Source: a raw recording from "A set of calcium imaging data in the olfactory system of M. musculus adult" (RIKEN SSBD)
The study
The authors image calcium at several levels of the adult mouse olfactory system by in vivo two-photon microscopy, comparing activity during nasal airflow and during odors at several dilutions.

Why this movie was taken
It is one trial of a concentration series that also includes other dilutions, an acetophenone-containing mixture and a blank. The mouse is tracheotomized and artificially sniffed, one cycle per 0.6 s (inferred). GCaMP3 reports calcium in olfactory bulb mitral/tufted cells, probably their dendrites in glomeruli (inferred). The odor is a guaiacol-containing mixture at 1:2700 (from the file label; proportions unknown). Stimulus times are not recorded; onset at about 55 s is inferred from sampled trials, and offset is unknown. Both panels show the same 509 x 24 µm strip. Top: fluorescence in gray. Bottom: dF/F against the mean of 48-53 s, blurred by 4 µm: black no change, red +30%, yellow +80%, white +150% or more, blue -25%, cyan -50%. The 207 frames, 0.106 s apart, each average 3 scans and cover 48.0-69.8 s of a 73 s recording. Motion and bleaching are not corrected; detector offset is not subtracted.

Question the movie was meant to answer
Does mitral/tufted calcium change around the odor period at this dilution, and if so where, when and in which direction?

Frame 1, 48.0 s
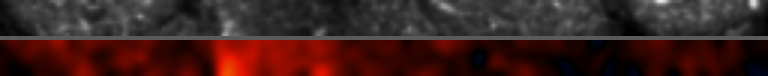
Mitral and tufted cells are the output neurons of the olfactory bulb. Each typically sends an apical dendrite into a single glomerulus, where axons of sensory neurons expressing the same odorant receptor release glutamate onto it. Excitation opens calcium entry routes in the dendrite, including voltage-gated channels, and GCaMP3 brightens as calcium binds; periglomerular, short-axon and granule cells can restrain that activity. Airflow alone can also drive the bulb, because sensory neurons respond to mechanical as well as chemical stimuli, so artificial sniffing may pace these cells without odor. The experiment asks what a dilute guaiacol mixture adds to this, and whether glomeruli are excited, suppressed or unmoved.

The strip crosses patches of fine-textured neuropil separated by darker gaps, probably several neighbouring glomeruli. About 7 s before the inferred odor onset, the circuit is already active: calcium is raised in one territory roughly 80 µm wide, about the size of a glomerulus, strongest at about +50% beside a gap, while most other neuropil sits only slightly above its mean. This probably reflects sniff-driven or spontaneous activity shared by dendrites of one glomerulus. Since this frame falls within the baseline window, it shows a high moment in ongoing fluctuation, and one frame cannot reveal its rhythm.

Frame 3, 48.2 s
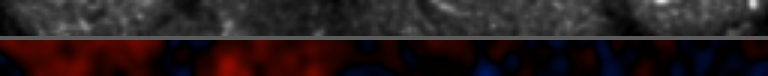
Mitral/tufted dendrites in the active territory are clearing calcium quickly: the brightest part, beside the gap, falls to roughly +15% in 0.2 s, and the territory as a whole drops from about +20% to +8%. Synaptic drive has probably dropped, letting pumps and exchangers remove calcium, while local inhibition may help silence the dendrites. A fall this quick fits the downstroke of a wave paced by the 0.6 s sniff, though less than one cycle has been seen and a spontaneous burst ending would look similar.

The glomeruli are not quite in step. The neuropil patch across the gap strengthens slightly at first, from about +10% to +13%, and is still near +8% when the far half has already returned to its mean, so it probably peaks slightly later. That difference argues against a uniform brightness or focus change. Elsewhere calcium settles near its mean; the scattered small dips there are too close to noise to count as inhibition.

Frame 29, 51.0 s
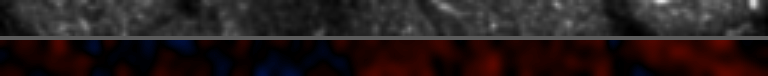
Mitral/tufted dendrites in every neuropil patch now rise and fall together about every 0.6 s, well before the inferred odor onset. As the first burst fades, calcium peaks near 48.6, 49.2, 49.8, 50.4 and 51.0 s with a dip between each, swinging only about 10-20% from trough to peak around the mean. The interval equals the artificial sniff, so airflow probably drives sensory neurons, and through them the dendrites, on each cycle. In other mice, blocking a nostril lowers resting glomerular calcium without abolishing it, so airflow supplies part of the basal drive [PMC13116878].

The glomeruli share the rhythm but not its exact timing. The far-end patch tends to lead by several tens of milliseconds and the near-end patch to follow last: at 51.0 s the far half is already about 5-7% up while the two near patches are only reaching their means. Sensory latency or local inhibition could set these delays. The troughs need not be active suppression, because the reference mean includes the active phases. Lateral displacement within a cycle is below 0.1 µm and the patches are out of step, so uniform movement explains the rhythm poorly, though slight axial movement could add to it.

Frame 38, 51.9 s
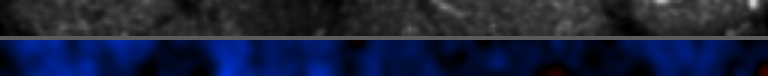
Mitral/tufted dendrites continue the sniff-paced cycle seen since the start, still before the inferred odor onset. Calcium peaks near 51.1 s, dips by 51.3-51.4 s, peaks again near 51.6 s and is low by 51.9 s. In the far half the peaks reach about +5-10% and the troughs about -5 to -10%.

The patch beyond the first gap behaves differently: its peaks no longer rise above its mean, and it sinks to about -11%. It was the territory active at 48.0 s, so this is mostly the slow loss of that earlier activity, which lifted its reference mean. The near-end patch likewise only reaches its mean at its peaks. Slow, glomerulus-specific changes in excitability or inhibition therefore ride on the shared airflow rhythm.

Each downstroke takes roughly 0.2-0.3 s, brisk for GCaMP3, so a small movement component cannot be excluded. Because this low phase recurs without odor, a later single dip alone would not show odor-evoked suppression.

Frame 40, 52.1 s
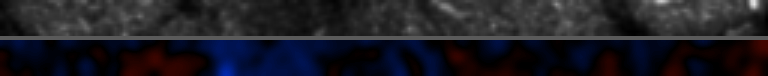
Mitral/tufted dendrites enter another sniff-driven upstroke, still about 3 s before the inferred odor onset. Calcium stays low in all glomerular neuropil through 52.0 s, then rebounds within one frame: the near-end patch climbs from about -9% to its mean, the far-end patch from about -6% to its mean, and the middle of the row also returns to its mean. Coming 0.6 s after the previous rise, it continues the airflow-paced rhythm.

The rebound is uneven. The dim neuropil just beyond the first gap stays about 5-10% below its mean, continuing its slow decline, so its dendrites are less active than during the early burst or more strongly inhibited. A rise of under 10% in a tenth of a second is within reach of GCaMP3 when many dendrites fire together, but sniff-locked tissue movement could also lift the signal, and dim neuropil gives the least reliable percentages.

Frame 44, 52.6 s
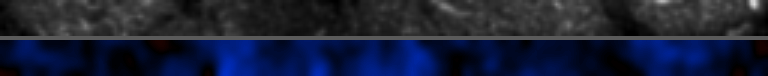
Mitral/tufted dendrites complete another rise and fall, still before the inferred odor onset. Calcium peaks at 52.2-52.3 s, reaching about +10% in the near-end patch but only a few percent in the far half, then drops until nearly the whole row lies below its mean at 52.6 s. It comes 0.6 s after the previous high, as sniff pacing predicts.

The glomeruli leave the peak in sequence: the far-end patch crests first, near its mean at 52.1 s, and is already dipping at 52.3 s, while the near-end patch keeps some elevation until 52.4 s. The same order ran through earlier cycles, so it probably reflects glomerulus-specific sensory latency or local inhibition; uniform axial movement would not produce it, though tilting tissue might. The neuropil beyond the first gap barely joins the upstroke, partly because earlier activity lifted its mean. The near-end patch now shows the largest peak, so peak size varies from sniff to sniff.

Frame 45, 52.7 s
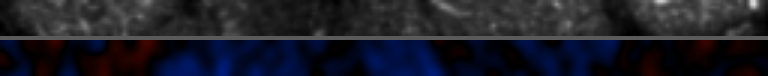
Mitral/tufted dendrites begin another sniff-driven upstroke, led by the far-end patch. Its calcium returns from about -8% to its mean within one frame, while the near-end patch moves from just below its mean to just above it. The start comes about 0.6 s after the rebound at 52.1 s, as artificial sniffing predicts, and still about 2 s before the inferred odor onset.

The neuropil beyond the first gap and its far-side neighbour stay about 5% below their means, and the middle about 3% below, so they are slightly later or more weakly driven in this cycle. The far-end patch both dips and recovers ahead of the others, which fits a steady phase lead of its sensory input. The other patches change within the same tenth of a second, too close in time for their order to be read from one frame, and these changes are near the noise.

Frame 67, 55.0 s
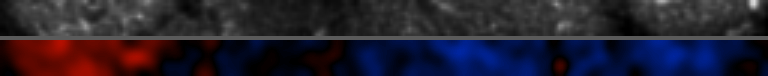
Mitral/tufted dendrites keep to the sniff rhythm until just before 55 s, when the near-end patch breaks from it. Calcium peaks near 52.9, 53.4, 54.0 and 54.7 s and dips between, with swings of about 10-20%. The patch beyond the first gap recovers its share of the rhythm, peaking at about +10% at 54.0 and 54.6 s, so its weak drive near 52 s was temporary. At 55.0 s the far half is in its usual trough, about -6 to -10%, but the near-end patch climbs to about +13%, with parts near +20%, when it should only be leaving its own trough.

The far-half dip matches earlier troughs and does not show odor suppression. The early near-end rise cannot be credited to odor either: in the blank trial of this series the same patch jumps by a similar amount at 55.2-55.4 s. Its sensory neurons may respond to a pressure, flow or residual-odor change when the delivery line switches. The opposite signs argue against uniform axial movement, though not against tilt.

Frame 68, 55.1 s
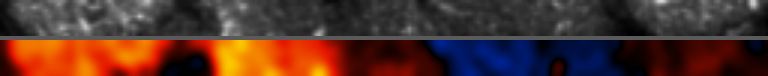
Mitral/tufted dendrites of two neighbouring glomerular territories are now strongly excited, and in one of them this is probably the start of the odor response. Calcium in the patch beyond the first gap jumps within one frame from its mean to about +35-70%, several times any earlier sniff peak. That territory is about 80 µm wide, so many dendrites of one glomerulus probably receive sensory glutamate together, opening calcium routes fast enough for GCaMP3 to brighten in 0.1 s. In the blank trial this patch stays within about 10% of its mean here.

The near-end patch climbs to about +25-55%, but the blank trial shows a jump of the same size there, so its response is mostly to the switch in delivery rather than to guaiacol, which may also be why it leads by about one frame. The gap between the two patches stays near its mean and the middle stretch remains about 8% low, which argues against focus change as the main cause. The far-end patch recovers to about +8%, still within its sniff range. Repetition over later sniffs will test whether the excitation lasts.

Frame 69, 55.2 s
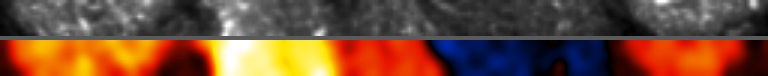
Odor-evoked excitation is probably spreading to more glomeruli, each joining after its own delay. In the patch beyond the first gap, mitral/tufted calcium about doubles its rise in one frame, to roughly +80-150%, far above any earlier sniff peak. Its far-side neighbour climbs from about +10% to +35%, and the far-end patch from about +8% to +40%, now well outside its sniff range. In the blank trial neither the strongest patch nor the far-end patch does anything comparable; the far-side neighbour rises there too, but only to about +25% at its first peak. The near-end patch, first to rise, gains more slowly, at about +55%, no more than in the blank.

The steps in calcium at the territory borders suggest separate glomerular inputs of different strength and latency, rather than calcium spreading through tissue. Between the responders, a stretch about 110 µm wide stays roughly 5-10% low. Its receptors may be less sensitive to this mixture, or neighbours may recruit interneurons that inhibit it, but earlier troughs were nearly as deep, so suppression is unproven.

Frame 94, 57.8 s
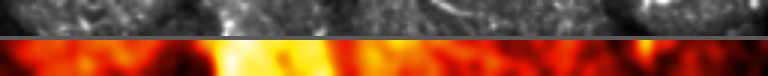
Odor-evoked excitation now holds across several sniffs, with calcium rising on each sniff in every responding territory, which makes a spontaneous burst unlikely. The patch beyond the first gap plateaus near +140%, exceeding +150% in places, from 55.6 to 57.4 s, so receptor input probably keeps its mitral/tufted dendrites firing; its troughs then deepen, to about +100% at 57.8 s. Its far-side neighbour swings between about +50 and +90%, against +10-25% in the blank trial. The far-end patch peaks near +70% at 55.7 s, then reaches less on each sniff, about +40% by 57.4 s, apart from one persistent focus, as expected from adaptation or growing inhibition.

The near-end patch falls from its first jump to about +10% by 56.2 s, then builds again to sniff peaks near +40%. In the blank the first jump also occurs but is followed by a return below the mean, so here it is the later, sustained part that depends on odor.

The middle stretch joins about one sniff late, at 55.7-55.8 s, and is recruited in steps: its sniff peaks reach about +13, +32, +48 and +52%, as a slender process, probably a dendrite, brightens within it. Weaker input that accumulates over sniffs, polysynaptic drive or release from inhibition could explain this.

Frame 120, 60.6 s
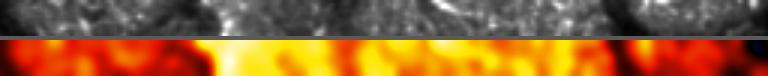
Odor-driven excitation persists in all the glomerular territories, and sniffing modulates it strongly in each. Mitral/tufted calcium beyond the first gap still exceeds +150% at its border on the highest sniffs but is declining overall: its peaks drop from about +130% at 58.1 s to +103% at 60.5 s, and its troughs from about +90% to +65%, perhaps from receptor adaptation or growing inhibition. The middle stretch does the opposite, its sniff peaks growing to about +65-70%, with its bright dendrite higher still. The far-side neighbour holds peaks near +75-80%, and the far-end patch eases to about +33%.

The territories follow one 0.6 s cycle at different phases. The far-end and strongest patches crest first, the far-side neighbour and middle stretch about 0.1 s later, and the near-end patch nearly opposite to the strongest patch, about +40-45% in the others' lows and +20% at their highs. Before the odor these patches were within about 0.05 s of one another, so odor has spread their timing apart, probably through different input latencies or local inhibition. Opposite signs disfavour uniform axial movement, though tilt could contribute.

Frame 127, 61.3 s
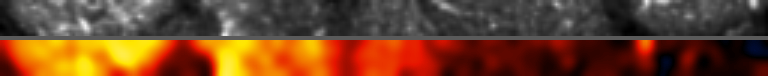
The odor response is now probably ending: mitral/tufted dendrites of the middle stretch fail to rise on the expected sniff and their calcium falls from about +67% to +10% by 61.3 s, its bright dendrite fading too. A decline over 0.7 s fits GCaMP3 losing calcium after firing stops. The patch beyond the first gap dips to about +60% at 60.9 s, rebounds to only +87% at 61.1 s and is back at +60%; its far-side neighbour makes a weaker rebound to about +56% and falls to +35%. The far-end patch drops close to its mean except for its focus.

The near-end patch does the reverse, jumping from about +35% at 60.9 s to +70% at 61.2 s, its highest yet. The blank trial has a jump there at the same time, 61.2-61.3 s, to about +45%, just as it had at 55 s. This patch therefore seems to respond to switching of the delivery line, and the pair of jumps suggests that odor was on for about 6 s and has just been turned off. Release from lateral inhibition could add to the near-end rise but is not needed to explain it.

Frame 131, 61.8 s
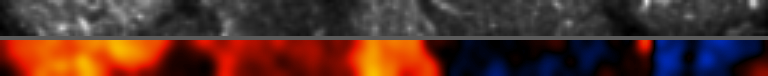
Mitral/tufted excitation is running down in several glomeruli together, as expected soon after the probable odor offset near 61.1 s. Calcium in the patch beyond the first gap, until now the strongest responder, falls from about +60% to +18%, halving roughly every 0.2 s and passing the upstroke expected near 61.7 s; this smooth course is what GCaMP3 should show once firing stops. The near-end patch eases from its switch-related jump to about +47%, more slowly than in the blank trial.

The far-side neighbour instead turns upward, from about +33% to +50%, and now exceeds the strongest patch. It may be released from inhibition as its neighbour falls silent, or be driven by an after-discharge. In the blank trial this patch falls here, so the rise depends on the preceding odor.

The middle stretch returns to its mean, and the far-end patch sinks to about -9%, apart from its persistent focus. That dip deepens through the expected upstroke, hinting at suppression, but pre-odor troughs were about as deep.

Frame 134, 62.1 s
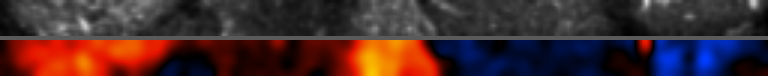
Mitral/tufted dendrites of the patch beyond the first gap, long the strongest responder, have almost fallen silent: calcium there slides smoothly from about +12% to +6%. This completes a fall of about 1 s without an upstroke, as expected if firing has nearly ceased and GCaMP3 is losing calcium. The 1:8100 trial shows the same fall to about +6% at the same moment, so this is a reproducible consequence of odor offset rather than a chance failure.

Its far-side neighbour holds near +50%, without sniff modulation, so sensory input or local inhibition still differs sharply across their border. The near-end patch peaks briefly at about +50% at 61.9 s, then eases to about +33%, a sniff-timed step in its decline.

The middle stretch drifts to about -5%, within its earlier range. The far-end patch reaches about -14% on average and -22% in places, slightly beyond its pre-odor troughs, and its sniff rhythm has faded; in the blank trial that rhythm continues. Suppression, or loss of the airflow drive, is therefore more plausible than a single low phase, while its focus stays raised.

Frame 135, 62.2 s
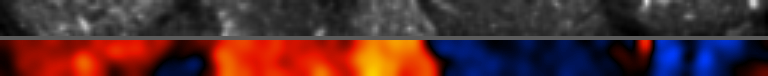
Mitral/tufted dendrites of the patch beyond the first gap are excited again, all together: calcium there jumps within one frame from about +6% to roughly +25-50%. The rise fills the territory and stops at the gap, which stays at its mean. This is what a synchronous volley of glutamate from one glomerulus's sensory axons would produce. The upstroke comes about 1.1 s after the one at 61.1 s, close to two sniff cycles, so these dendrites probably skipped one sniff around the odor offset. The 1:8100 trial shows the same pause and return within about 0.1 s of this one, so the timing is set by the stimulus. Residual odor reaching very sensitive receptors after a brief inhibition, or an after-response released once odor-evoked inhibition ends, could explain it; in awake mice, distinct mitral/tufted responses also follow odor offset, and released inhibition is one proposed cause [PMC13066794].

The neighbours do not share the jump, which argues against tissue movement as its main cause. The far-side neighbour holds near +54% and the near-end patch eases to about +24%. The middle stretch stays about 7% low and the far-end patch about 13% low apart from its focus, so suppression there remains possible but unproven.

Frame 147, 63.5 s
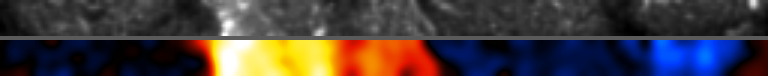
Mitral/tufted dendrites of the patch beyond the first gap recover and follow the sniffs again, although the odor pulse has probably ended. Calcium there reaches about +83% at 62.4 s, dips to +53%, then peaks above +100% at 63.0 and 63.5 s, exceeding +150% beside the gap. Peaks 0.6 s apart fit a renewed glutamate volley with each sniff, so its sensory neurons are probably still being driven, by residual odor or an airflow response sensitised by it. In the blank trial this patch stays near its mean.

The near-end patch falls from about +24% to its mean, with a small sniff upturn near 63.0 s. The blank trial shows the same patch returning to its mean after its switch-related jump, somewhat sooner, so inhibition by the recovering neighbour is not needed. The far-side neighbour eases slowly to about +42% with no visible sniff rhythm, as if its drive had become a slow after-discharge.

The far-end patch sinks from about -14 to -22% across two sniff cycles with its rhythm gone, and its focus fades out. A low sniff phase cannot explain that, and the blank shows no such dip, so odor-dependent suppression or loss of airflow drive is now likelier than drift.

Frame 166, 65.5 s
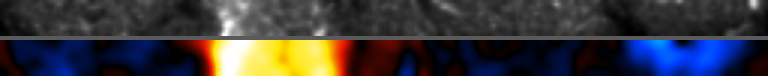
Excitation is narrowing to a single glomerular territory as the far-side neighbour drops out. Its mitral/tufted calcium falls from about +40% to +16% by 65.1 s, then to about +4% by 65.5 s, almost without sniff modulation. A decline over 2 s is much longer than GCaMP3 decay alone would need, so a slow after-discharge or a residual, fading input is probably running down.

The adjoining strongest patch stays strongly sniff-locked, with peaks of about +115% at 63.6, 64.2, 64.7 and 65.4 s and troughs of about +80% between. Its persistence rules out a general signal loss. Since odor probably ended near 61.1 s, either residual odor still reaches very sensitive receptors or its circuit now responds strongly to airflow alone. The first fits its sensitivity: at 1:8100 it responds almost as strongly as here during the odor, while the middle stretch hardly responds. The near-end patch follows its small sniff rhythm around a mean of about -5%, no different from the blank trial, so mutual inhibition between the two patches is not supported.

The far-end patch stays flat near -23%, about -30% in places, and the dip spreads slightly toward its gap. Suppression is likelier still, since the blank stays near -4%.

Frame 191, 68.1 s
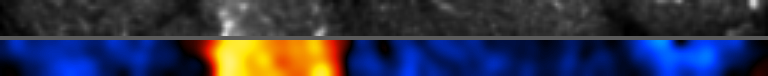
Excitation is now confined to one glomerular territory, while mitral/tufted dendrites in some of its neighbours sink below their pre-odor mean. The far-side neighbour, the last other responder, holds near +4% until 66.3 s, fades by 66.8 s and reaches about -14% by 68.1 s. It stays there in both sniff phases, so this is more than a trough. The strongest patch keeps peaking on every sniff, at about +110-116% near 66.0, 66.5, 67.2 and 67.8 s, with troughs of about +70-80%, so its drive remains tied to airflow about 7 s after the probable odor offset.

The near-end patch settles near -12% and the middle stretch near -8%. The blank trial shows about -8% and -1% late in the recording, so the near-end dip is mostly not odor-specific and the middle one is slight. The far-side and far-end patches differ: about -14 and -22% here, only about -6% in the blank. Interneurons recruited by the active glomerulus may inhibit them, or adapted sensory neurons may no longer supply the airflow drive included in the baseline. The far-end patch has lost its sniff rhythm while the near-end patch keeps its own, which fits lost drive or shunting inhibition in that glomerulus better than bleaching or tissue movement.

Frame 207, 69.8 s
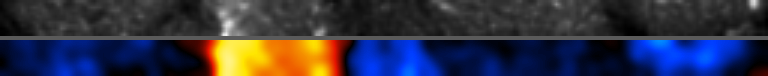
The bulb has reached a slowly changing pattern: one excited glomerulus among weakly suppressed or unmoved neighbours. Mitral/tufted calcium in the strongest patch still peaks on each sniff, near 68.3, 69.0 and 69.6 s at about +100-108%, with troughs of about +60-70% between. Peaks and troughs are both about 10-15% of baseline below their level near 65 s, so the drive is only slowly waning more than 8 s after the probable odor offset. Residual odor at sensitive receptors would decline like this; an after-response sustained within the bulb is the alternative, though its tight sniff-locking favours continuing sensory input.

The far-side neighbour stays near -18% and the far-end patch near -22%, both almost flat, while the middle stretch stays close to its mean with small sniff peaks. This selectivity, and the much smaller late dips in the blank trial, argue against bleaching as the main cause. Inhibition simply fading with distance from the active glomerulus fits poorly, since the farthest patch is lowest; selective interneuron connections or lost airflow drive are possible. The near-end patch cycles regularly every 0.6 s between about -5 and -14%, near its blank level.

Against the blank, the sustained rises during the odor, the strongest patch's persistence and the two deeper dips depend on the odor, whereas the near-end jumps at 55 and 61 s do not.

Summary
Each olfactory glomerulus pools axons from sensory neurons sharing a receptor, and their glutamate excites mitral/tufted dendrites while interneurons shape the response. Before the inferred odor onset, calcium in every territory cycles with a 0.60 s period by about 10-20%, matching the artificial sniff; the far-end patch leads by roughly 50 ms. At 55.0-55.2 s the near-end patch, the patch beyond the first gap, its far-side neighbour and the far-end patch rise; the middle stretch joins about one sniff later and builds over several sniffs. All then follow the sniffs at increasingly different phases. From about 61.1 s most responses collapse together, marked by a second near-end jump, so the odor probably lasted about 6 s. The strongest patch falls to about +6% at 62.1 s, then resumes sniff-locked activity that persists to 69.8 s. Its far-side neighbour decays slowly and then sinks below its mean, and the far-end patch loses its sniff rhythm and stays near -22%. Residual odor, after-responses, adaptation and interneuron inhibition could all contribute; this movie cannot separate them.

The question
Yes, calcium changes in both directions, and the blank trial shows which changes depend on odor. From 56.5 to 60.8 s the strongest patch (about 80 µm wide) averages +108%, its far-side neighbour +68%, the middle +44%, the near-end patch +31% and the far-end patch +29%; in the blank they average +8, +12, -2, -10 and -2%. The near-end jumps at 55 and 61 s also occur in the blank (to about +60 and +45%), so they probably follow switching of the delivery line. Decreases come after about 61.5 s, clearest in the far-end patch (-22% against -6% in the blank late in the recording) and the far-side neighbour (-15% against -6%); the near-end dip matches the blank. Offset near 61.1 s is inferred, each condition is one trial, and axial movement was not measured.

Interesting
1. The near-end patch jumps at both presumed switches, even without odor. Its sensory neurons may sense pressure or flow, or trace odor in the line. I am confident of the match with the blank, not of the cause. Record flow at the nose and switch between two clean-air lines with flow matched and mismatched.

2. The strongest patch nearly falls silent about 1 s after the probable offset, jumps back at 62.2 s and stays sniff-locked for over 7 s. The 1:8100 trial repeats this; at 1:300 its excitation collapses during the odor and has not returned in the same way by 69.8 s. Many mitral/tufted glomeruli, especially sensitive ones, respond less at higher concentration, probably through inhibition [PMC11908152]; sensory adaptation could add to this. Confidence is high for the pattern, low for the mechanism. Image sensory axon terminals and mitral/tufted dendrites together while measuring odor in the nose.

3. The far-end patch switches from excitation (about +70% at its peak) to a sustained dip and loses its sniff rhythm, from about 6% amplitude before odor to 1% or less, while the near-end patch keeps its own. Lost airflow drive or local inhibition would do this; bleaching or movement would not readily. Confidence is moderate. Block local GABA receptors, and test whether its sensory axons still follow airflow.

